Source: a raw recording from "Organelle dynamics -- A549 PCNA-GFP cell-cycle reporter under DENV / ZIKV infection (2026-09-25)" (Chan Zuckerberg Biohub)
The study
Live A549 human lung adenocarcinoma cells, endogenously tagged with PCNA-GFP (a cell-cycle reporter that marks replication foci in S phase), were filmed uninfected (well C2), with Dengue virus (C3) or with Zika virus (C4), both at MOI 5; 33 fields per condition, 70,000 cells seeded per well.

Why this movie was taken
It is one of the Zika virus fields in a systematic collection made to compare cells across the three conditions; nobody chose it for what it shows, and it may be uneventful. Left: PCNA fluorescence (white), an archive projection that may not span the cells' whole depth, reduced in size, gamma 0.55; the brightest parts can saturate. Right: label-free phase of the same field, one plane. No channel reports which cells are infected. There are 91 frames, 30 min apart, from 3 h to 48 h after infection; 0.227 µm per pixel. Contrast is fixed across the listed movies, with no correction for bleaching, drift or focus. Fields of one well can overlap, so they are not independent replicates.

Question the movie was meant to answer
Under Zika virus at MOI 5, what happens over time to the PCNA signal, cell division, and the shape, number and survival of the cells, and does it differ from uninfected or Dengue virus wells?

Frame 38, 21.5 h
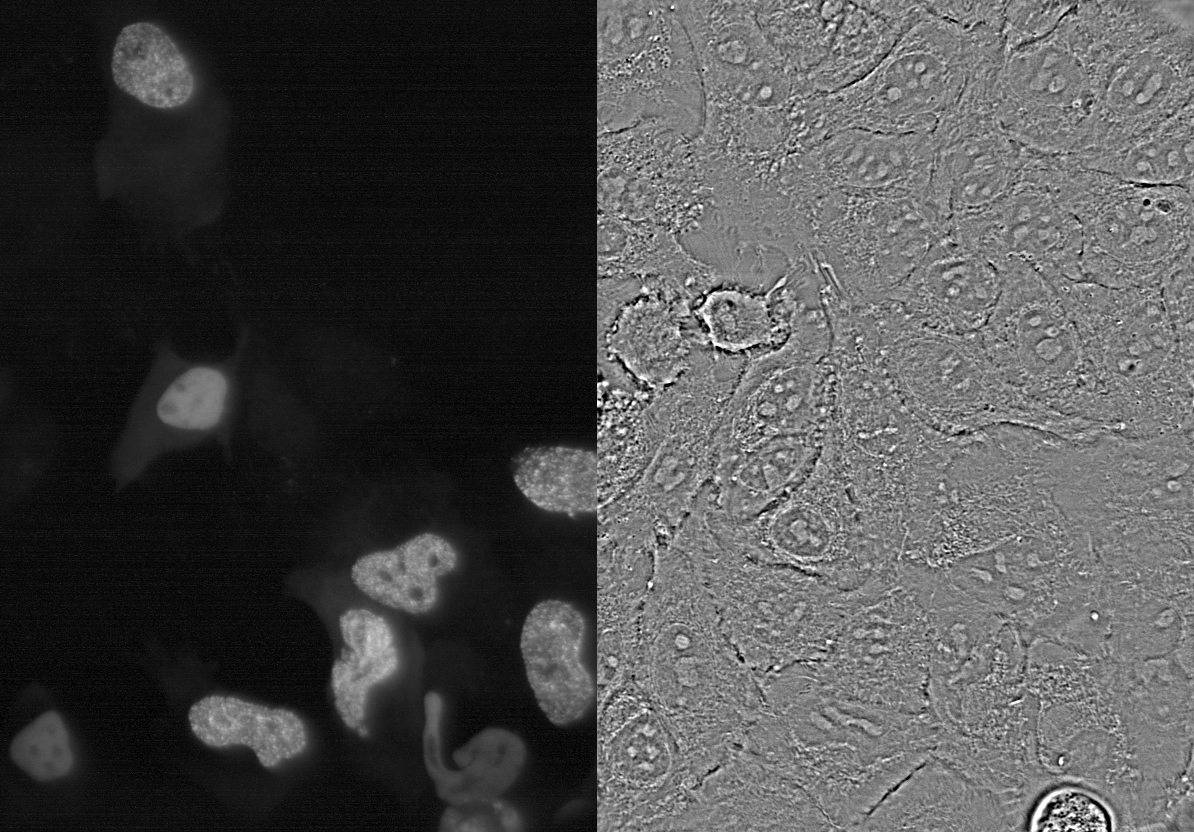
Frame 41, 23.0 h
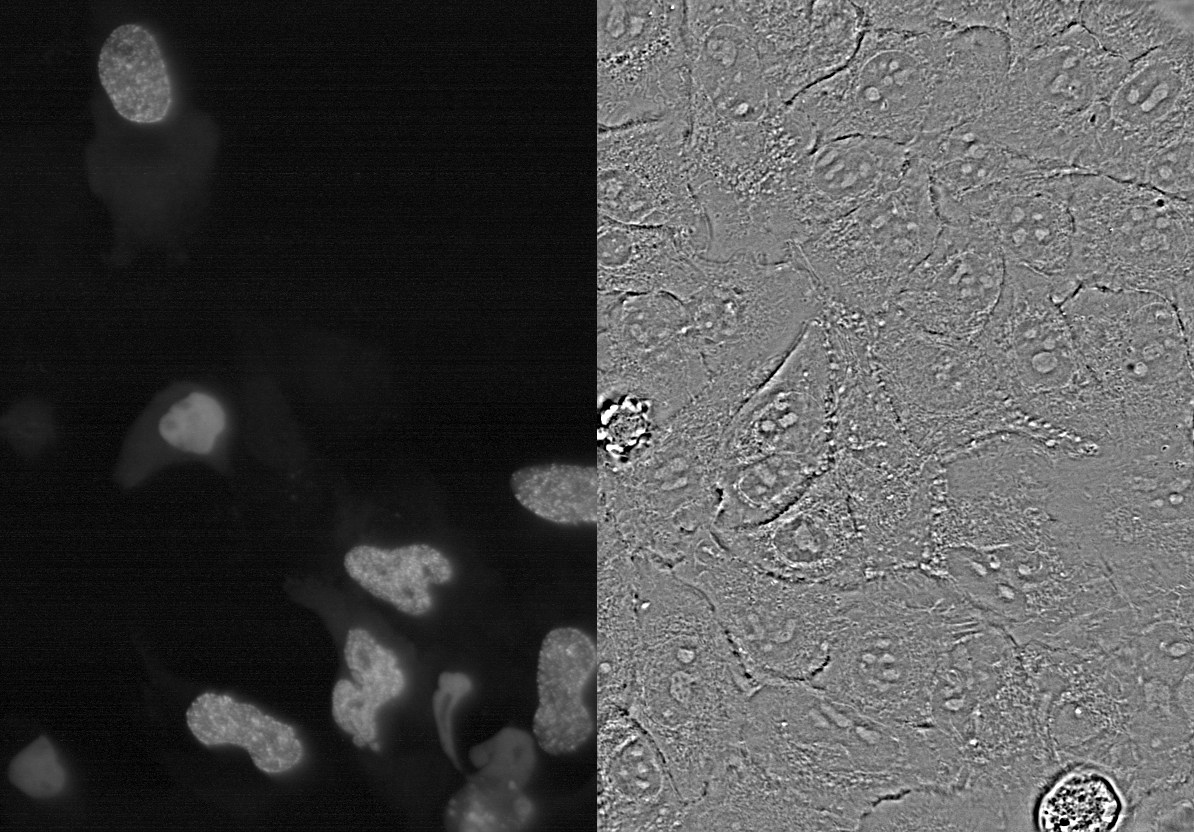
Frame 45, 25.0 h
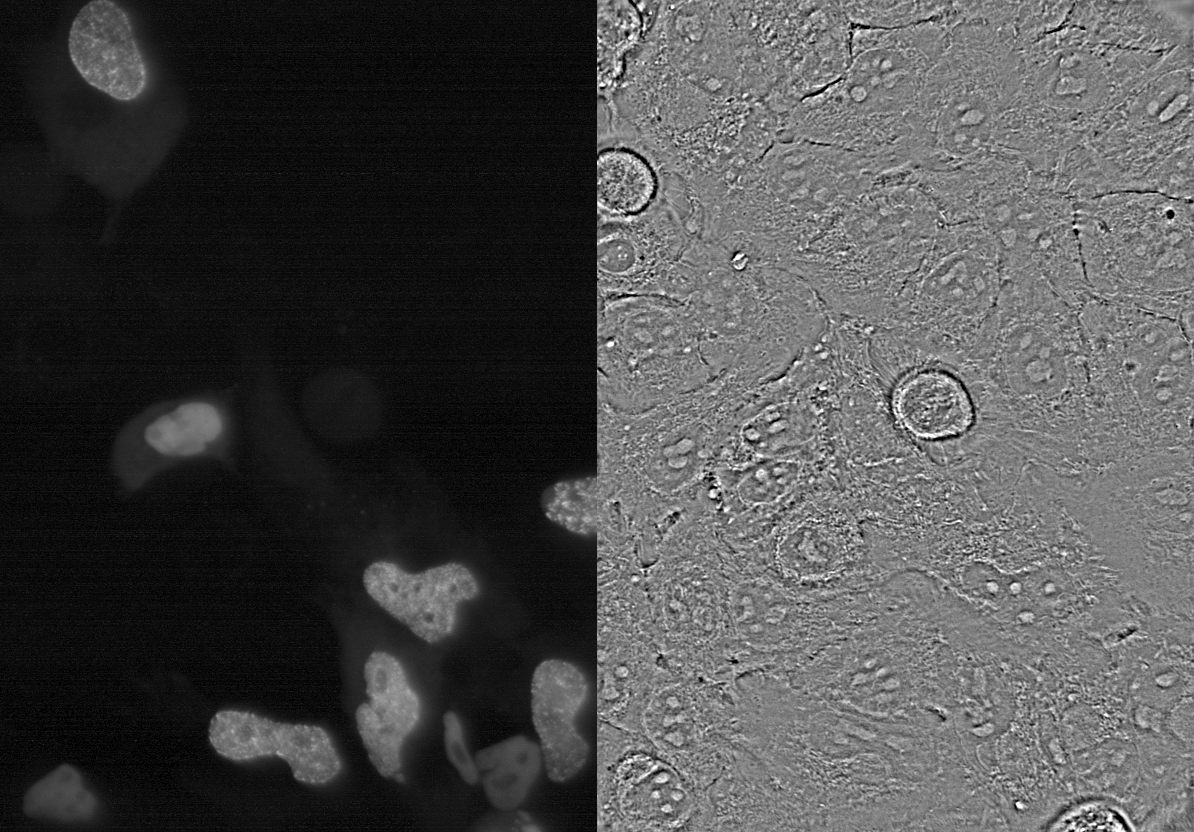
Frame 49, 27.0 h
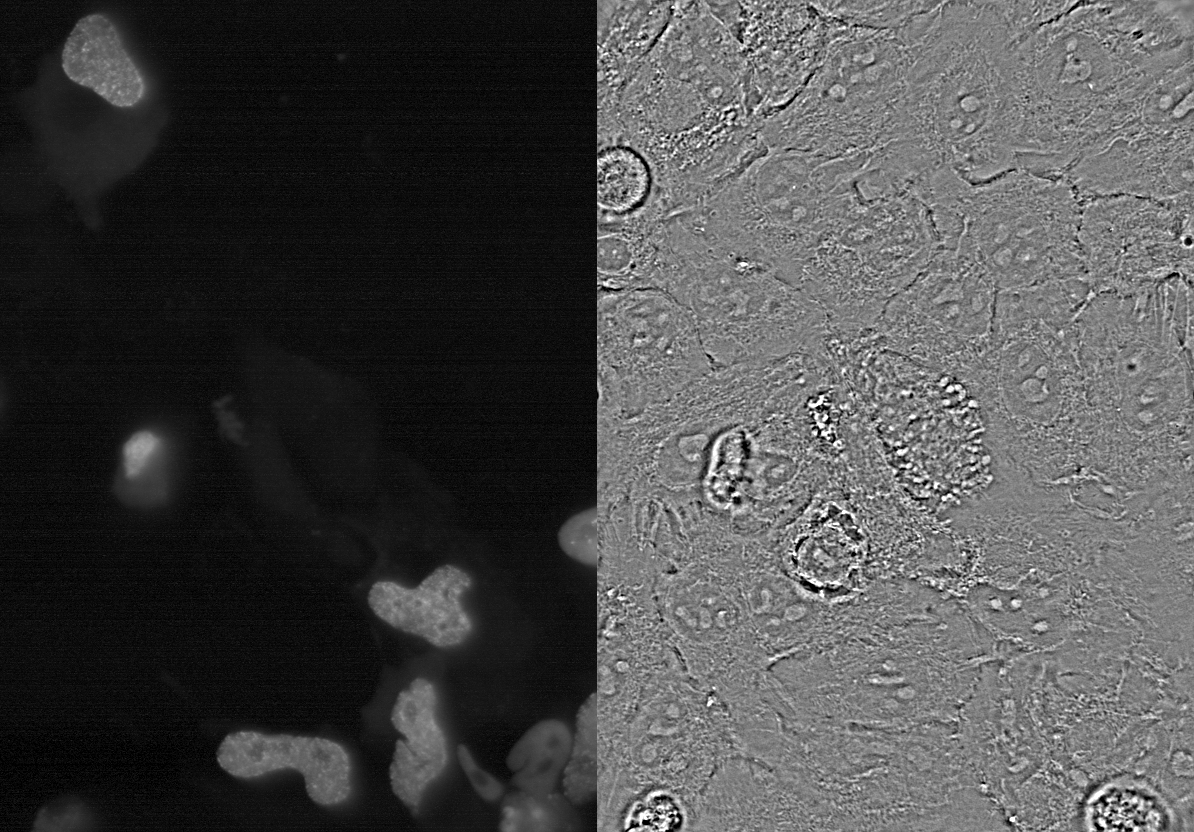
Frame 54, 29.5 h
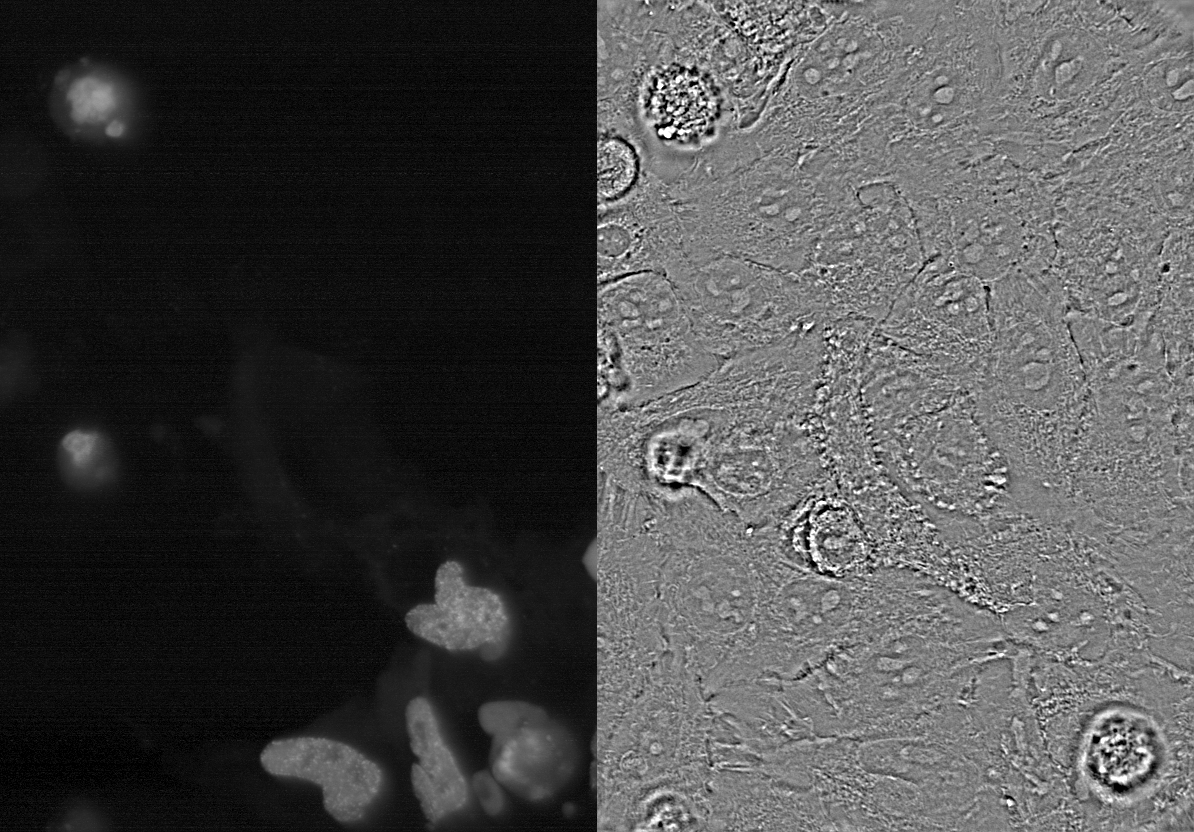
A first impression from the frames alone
Interphase nucleus throws out a finger that detaches as a lasting fragment. Seen: while the adjoining cell blebbed and died (20.0 to 21.0 h), this nucleus gained a long bulb-tipped finger by 20.5 h. The neck thinned, no connection was visible by 23.0 h, and the PCNA-containing fragment stayed separate until 35.5 h, before the cell apparently died at 36.0 h. Micronuclei usually arise from mitosis; no mitosis occurred here. Inference: external pulling by the dying, contracting neighbour or internal squeezing may have drawn out a weak part of the lamina. The match in time with the neighbour's collapse is not yet proof of cause. The fragment may lack DNA, because PCNA only shows nuclear contents.

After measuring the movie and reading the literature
Nucleus in Zika-exposed culture stretches out a lobe
In a Zika-exposed culture, one already crumpled nucleus that was not dividing stretched a lobe into a long finger that looked cut off, was joined again in one later frame and then parted, so it may have thinned rather than broken.

Whether this lobe was truly cut off cannot be tested here: there is no z-stack, no DNA or envelope dye, and only one frame per 30 min. No marker shows that the cell was infected.

What is seen is one nucleus. Dim and non-replicating, it was compact at 20.0 h and at 20.5 h carried a finger about 20-24 µm long with a bulb at the tip. The neck thinned, and a column through the gap at 23.5 h read at cytoplasm level. It did not divide while in view, from about 11 h until its loss near 36 h.

Two parts of the first description fail. The piece did not stay apart: it lay against the nucleus at 25.0-25.5 h, a neck about 1.4 µm wide joined them at 26.0 h, and the gap returned at 26.5 h. That join is one frame. Neck-line values do not prove it, as 24.0-24.5 h read no lower than 26.0 h; a tilted tether or overlap in the projection could make either the gap or the join. A dead cell covers part of the junction later. Second, the nucleus was already notched at 14 h and lobed by 15-16.5 h, hours before the neighbour blebbed at 20.0 h. The finger is best read as an existing lobe stretched out. It holds a nucleolus-like body, so chromatin is likely but not shown.

The cause is untested. The neighbour's collapse falls in the same frame interval and may have triggered the stretch, but the finger points away from it. A second nucleus, in Zika field C4_0253, shed nucleolus-bearing pieces at 36-42 h with no dying cell seen against it. That makes 2 nuclei in 2 of 3 Zika fields of one well, against 0 of 2 uninfected and 0 of 1 Dengue fields, from sampled frames; a third Zika field is ambiguous. Low-solidity objects were 19-36% in Zika, 20% in Dengue and 4-11% in uninfected, but many are not nuclei, and a cruder segmentation gave a high late value in an uninfected field. Some nuclei here were misshapen soon after division, so infection need not be the cause.

Finger and nucleus flank a smooth body about 10 µm wide. It may be a Zika replication compartment or an out-of-plane nucleus; none was clear in C4_0253.

The record has no paper. Nearest is interphase budding coupled to blebbing of the same cell (PMC3206950). What remains new is a whole lobe stretched over hours in a Zika-exposed A549 culture.

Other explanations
1. The dying neighbour set off the final stretch. For: same 30 min as its collapse, and the dead cell lies at the finger's base. Against: lobes came first; the finger points away, so a direct pull fits poorly (squeezing or recoil could); no such neighbour in C4_0253. As trigger 35-40%; as sole cause about 10%. One event, so timing cannot be tested statistically.

2. Bridge never broken, only too thin or outside the projected depth. For: the neck at 26.0 h and ambiguous readings at 24.0-24.5 h. Against: clear gaps at 23.5 and 26.5 h and apparent separation to 35 h. About 50%.

3. Pre-existing misshapen nucleus after an abnormal division, unrelated to virus. For: crumpled post-mitotic nuclei in these fields. Against: the focal nucleus gained lobes between 14 and 16.5 h while in view. About 30%.

4. Replication compartment wedging between lobes. For: smooth body in the concavity. Against: unmarked, could be an out-of-plane untagged nucleus; no comparable body seen in C4_0253; 3 of 10 discs not clearly smoother. About 20-25% as contributor.

5. Early apoptotic fragmentation. Against: the cell keeps PCNA in its nucleus for about 15 h. About 7%.

6. Fragment from another cell. Against: continuity at 20.5-22.5 h. Under 3%.

7. Artefact. The finger itself cannot come from projection, as it is seen in successive frames and in phase. The GAP and the REJOINING could: a tilted tether may leave the projected depth, or two overlapping parts may look joined. Saturation or drift: under 2%. Text panels skip frames, but all frames 30-56 were viewed.

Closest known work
PMC3206950 (opened by passages), nearest. Same: nuclear content bulging out and forming micronuclei in interphase, on a thin chromatin stalk, filmed live and tied to membrane blebbing; it compares this with herniations caused by viral proteins (HIV Vpr, reovirus sigma1s). Differs: COLO 320DM cells, blebbing of the SAME cell within minutes, lamin B1-negative buds, no virus. Left as new: a whole lobe with a nucleolus-like body, over hours, in a Zika-exposed A549 culture, with an apparent rejoining. That is 2 nuclei.

PMC13517270 (opened by passages). Same: large perinuclear Zika replication compartments, toroidal or spherical. Differs: SNB-19/HEK293T; no nuclear pinching in the passages read.

PMC10766649 (opened by passages). Flaviviruses, SUN2 and cytoskeleton; my terms found no nuclear-shape result.

Abstracts only: PMC7354628 (Dengue/Zika protease and nucleoporins); PMC7529418 and PMC11883274 (nuclear ruptures and blebs); PMC9093132 and PMC5180086 (Zika mitotic abnormalities in neural progenitors).

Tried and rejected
Automatic bottleneck path: failed in several frames through dim seeds or leakage into neighbours; values quoted only where the parts were isolated. Hand-drawn neck lines: do not separate 24.0-24.5 h from 26.0 h. First solidity segmentation: contaminated by merged nuclei and cytoplasm, and its late uninfected value (47%) runs against the reading. Second: rough support only, read with its gallery. A replication-compartment-like body in C4_0253: not clear. Not done: a curved-path neck measure in every frame, full tracking of uninfected and Dengue fields, depth inspection (no z-stack), blind scoring. Searches for nuclear fission without mitosis returned mostly yeast; that is not proof of novelty.

